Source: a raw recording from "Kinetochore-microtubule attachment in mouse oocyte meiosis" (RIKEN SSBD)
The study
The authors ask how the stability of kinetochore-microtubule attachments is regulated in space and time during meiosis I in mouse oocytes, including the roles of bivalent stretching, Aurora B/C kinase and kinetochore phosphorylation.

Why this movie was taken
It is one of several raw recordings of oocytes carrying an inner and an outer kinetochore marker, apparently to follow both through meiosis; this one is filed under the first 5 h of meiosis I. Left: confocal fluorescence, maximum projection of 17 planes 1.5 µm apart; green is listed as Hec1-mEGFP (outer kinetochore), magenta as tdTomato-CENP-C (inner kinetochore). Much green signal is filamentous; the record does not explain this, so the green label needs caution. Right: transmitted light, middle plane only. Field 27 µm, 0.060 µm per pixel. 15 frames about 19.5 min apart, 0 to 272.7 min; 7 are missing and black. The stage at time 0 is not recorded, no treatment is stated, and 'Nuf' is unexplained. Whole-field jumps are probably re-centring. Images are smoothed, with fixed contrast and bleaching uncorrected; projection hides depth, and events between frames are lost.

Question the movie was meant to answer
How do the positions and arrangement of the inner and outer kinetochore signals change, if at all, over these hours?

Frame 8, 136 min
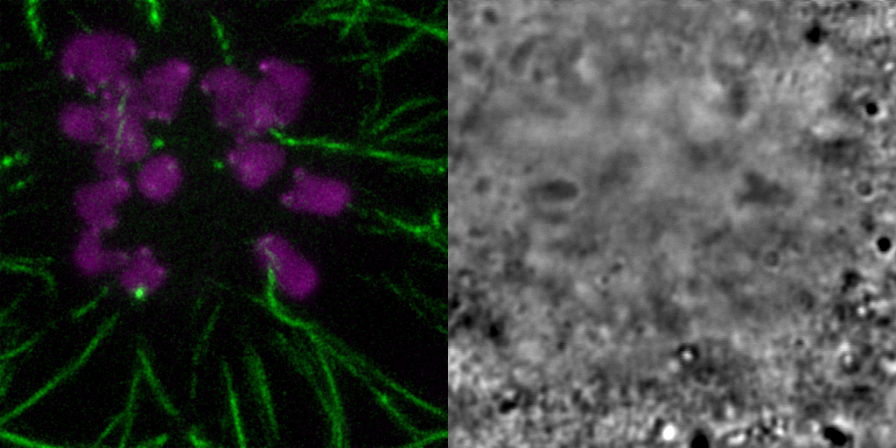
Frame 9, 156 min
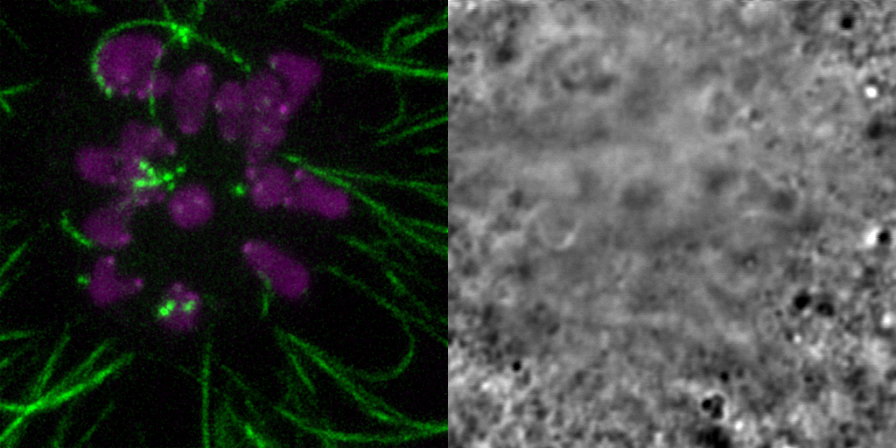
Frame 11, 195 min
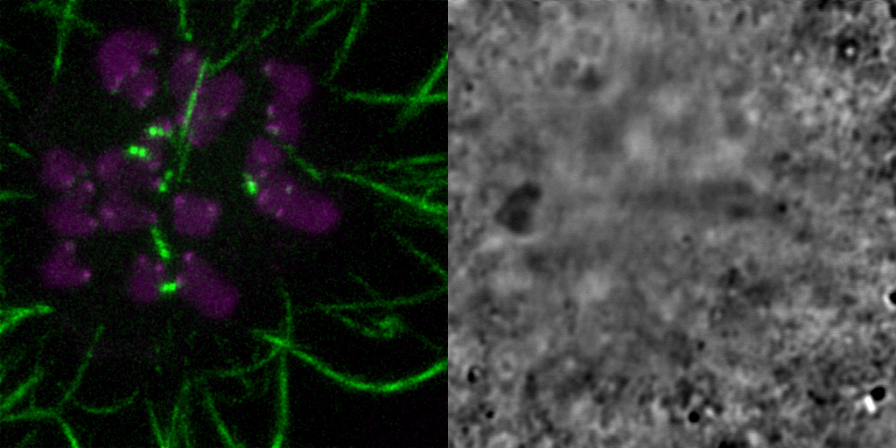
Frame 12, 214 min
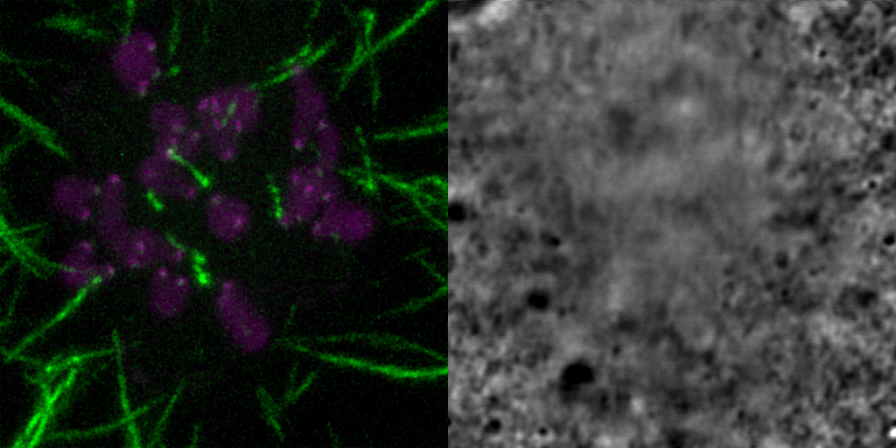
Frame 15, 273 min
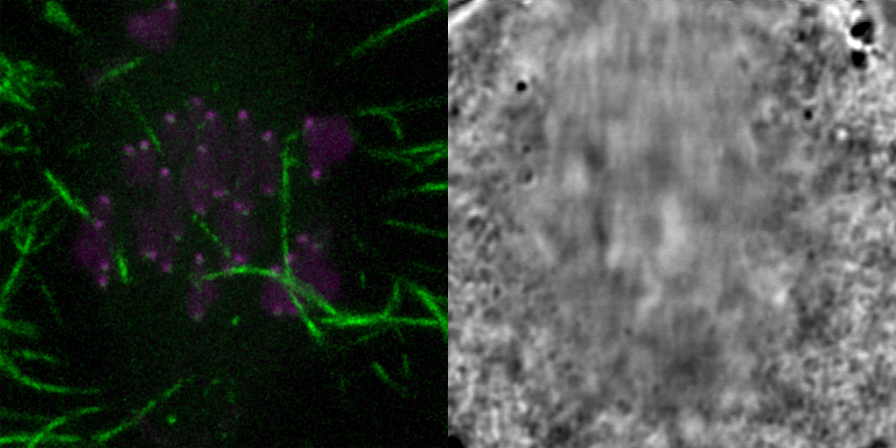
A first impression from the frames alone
Bright Hec1-mEGFP bodies seem to progress from single spots to clusters, doublets and beaded rods, then go. Seen: a few isolated bright spots at 136 min, a cluster at 156 min, dumbbell-like doublets and short rods at 195 min, longer beaded rods at 214 min, and few left at 273 min. Most outshine kinetochore Hec1 and lack a CENP-C focus. Inference: the order resembles stepwise end-to-end assembly of a Hec1 polymer or growth of short microtubule bundles, followed by disassembly or absorption as the spindle becomes bipolar. Individual bodies cannot be followed across 20-40 min gaps, so the order is a population reading.

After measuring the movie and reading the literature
Bright Hec1 rods may be stray filament pieces
Bright green dots, pairs and short rods do appear among the chromosomes of this mouse egg cell, but rods were already there before the dots, so a fixed dot-to-rod build-up is not supported; they may simply be pieces of the green filaments seen throughout the cytoplasm from the start.

The green label here is a kinetochore protein, Hec1, yet long green filaments lie in the cytoplasm before the nucleus breaks down, in both oocytes filmed that early. The first reader saw compact bodies between the chromosomes and proposed that they build up from dots into rods.

What cannot be tested comes first. No body can be followed over 19-58 min gaps; there is no tubulin or pericentrin label and no low-dose control; and a maximum projection hides depth. Identity, mechanism and cause are therefore inferred.

The bodies are seen in this oocyte. Bright area inside the projected chromatin outline is 0.8-1.0 um2 at 0-78 min, 0.38 at 136, about 2.2 at 156 and 195, then 0.93 and 0.36 at 214 and 273 min. Most bodies have no magenta excess.

The sequence is not supported. Two rods of 1.2 and 1.6 um are already inside the outline at 58 and 78 min, before the single spots. Of three other early oocytes none shows the full order, but they are not a clean negative: in L20 the longest inside object goes from about 0.5 to 1.5 um and then disappears, partly like the claim; in L26 it shrinks from 4.8 to about 0.5 um; L1 shows no trend. The movies were not aligned to nuclear breakdown.

The reading I favour, at about 65%, is that the bodies are pieces of the same filament population. Pieces outside the chromosome zone are beaded in four of four early movies (84 of 217, against 28 of 74 inside), with spacing of 0.69 um outside and 0.72 um inside. Against it, in the main movie beading is commoner inside (13 of 28) than outside (9 of 35), and the inside area rises transiently.

Projection and plane spacing might have made some beads: a simulated tilted rod does so at the observed spacing. But real pieces are beaded as often with 0.5 um planes (16 of 43) as with 1.5 um planes, and the predicted short-and-bright relation came out reversed. Sampling is neither established nor excluded.

Microtubule-organising centres, the nearest known structures I read about (PMC4501430), fragment in the same period and remain a rival. The probable source paper (Dev Cell 2015) was not readable; its abstract does not mention the bodies. What is left as new is small: bright Hec1 bodies lacking CENP-C, most likely a side effect of the label.

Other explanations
1. Stepwise end-to-end Hec1 assembly then disassembly (about 10%). For: spots, cluster, doublets, longer rods in frames 8-12 of 1 oocyte; a partial rise and loss of length in L20. Against: 2 rods at 58 and 78 min precede the spots; L26 runs 4.8, 1.8, 1.3, 0.7, 0.9, 0.4, 0.5 um, the reverse; bead spacing is variable (CV 0.43 outside).
2. MTOC fragments carrying Hec1 (about 15%). For: place and stage; PMC4501430 reports ribbons, fragmentation after NEBD and distribution to two poles. Against: beaded pieces also lie outside the hull; magenta patches at the poles of the 5 h and MII spindles are only weakly green (34-47 vs ring 19-39 in the first frames), but these patches are unidentified and that they are MTOCs is my guess. No pericentrin label.
3. Spindle microtubule bundles coated by Hec1 (about 10%, may overlap the best reading). Against: later spindles show only a diffuse green haze, which does not exclude bundles earlier.
4. Beading from projection or plane spacing (contributor, not an identity; undecided). See tried_and_rejected. Motion during a stack could also split one object into several spots.

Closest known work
Nearest opened: PMC4501430 (passages): MTOCs stretch into ribbons before NEBD, fragment after it and go to two poles. Same cell and stage, a similar picture of dispersed pieces; different proteins (MTOC markers), and Hec1 was not shown there in the passages read.
PMC7253481 (passages): same laboratory, injected Ndc80 in mouse oocytes, kinetochore imaging with 17 planes at 1.5 um; no Hec1 filaments or bodies in the passages read.
PMC12214816 (passages): NDC80-NUF2 in spindle bipolarization with exogenous NDC80; no rods in the passages read.
Not opened, abstracts or openings only: PMC3659288 (Hec1 in G2-M and early prometaphase oocytes); PMC3030568 (Hec1 overexpression in HeLa); PMC13144512 (Ndc80:Ska oligomers at microtubule ends).
Left as new: only that Hec1-mEGFP marks bright CENP-C-free bodies in the chromosome zone of these oocytes, probably a labelling effect. No open paper found describes it; the search was limited and is not proof of absence.

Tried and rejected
Plane spacing: a simulated 3 um rod tilted 55-65 degrees at 1.5 um steps gave 2-3 beads 0.6-0.72 um apart; at 0.5 um the dips were shallow. Real objects did not agree: outside the chromosome zone 84/217 beaded at 1.5 um, 16/43 at 0.5 um, Fisher p = 1.0; with 3 or more beads 14/217 vs 4/43, p = 0.51. In the 0.5 um set the 5 h movie gave 16/30 and the partly saturated MII movie 0/13, so pooling hides a difference, and the 5 h fraction is above the 1.5 um one: against my first expectation that sampling makes the beads. Stage, motion, brightness and saturation are confounded with step.
The prediction that end-on rods look shorter and brighter failed: length and peak correlated positively (rho +0.42 at 1.5 um, +0.46 at 0.5 um), though thresholding biases this. So reorientation from end-on to in-plane is unsupported.
A ridge-profile test found equal modulation (0.12-0.13 vs 0.11-0.13) but missed many short bodies and had no positive control in real data. An object test let kinetochore pairs in where red had bleached.
Thresholds of 90, 100 and 140 give different counts; contrast is set per movie, so brightness and areas are not comparable between movies and bleaching may contribute to loss. Main saturation is 0-105 pixels per frame at 255, highest in frames 9 and 11, when the bodies are brightest.

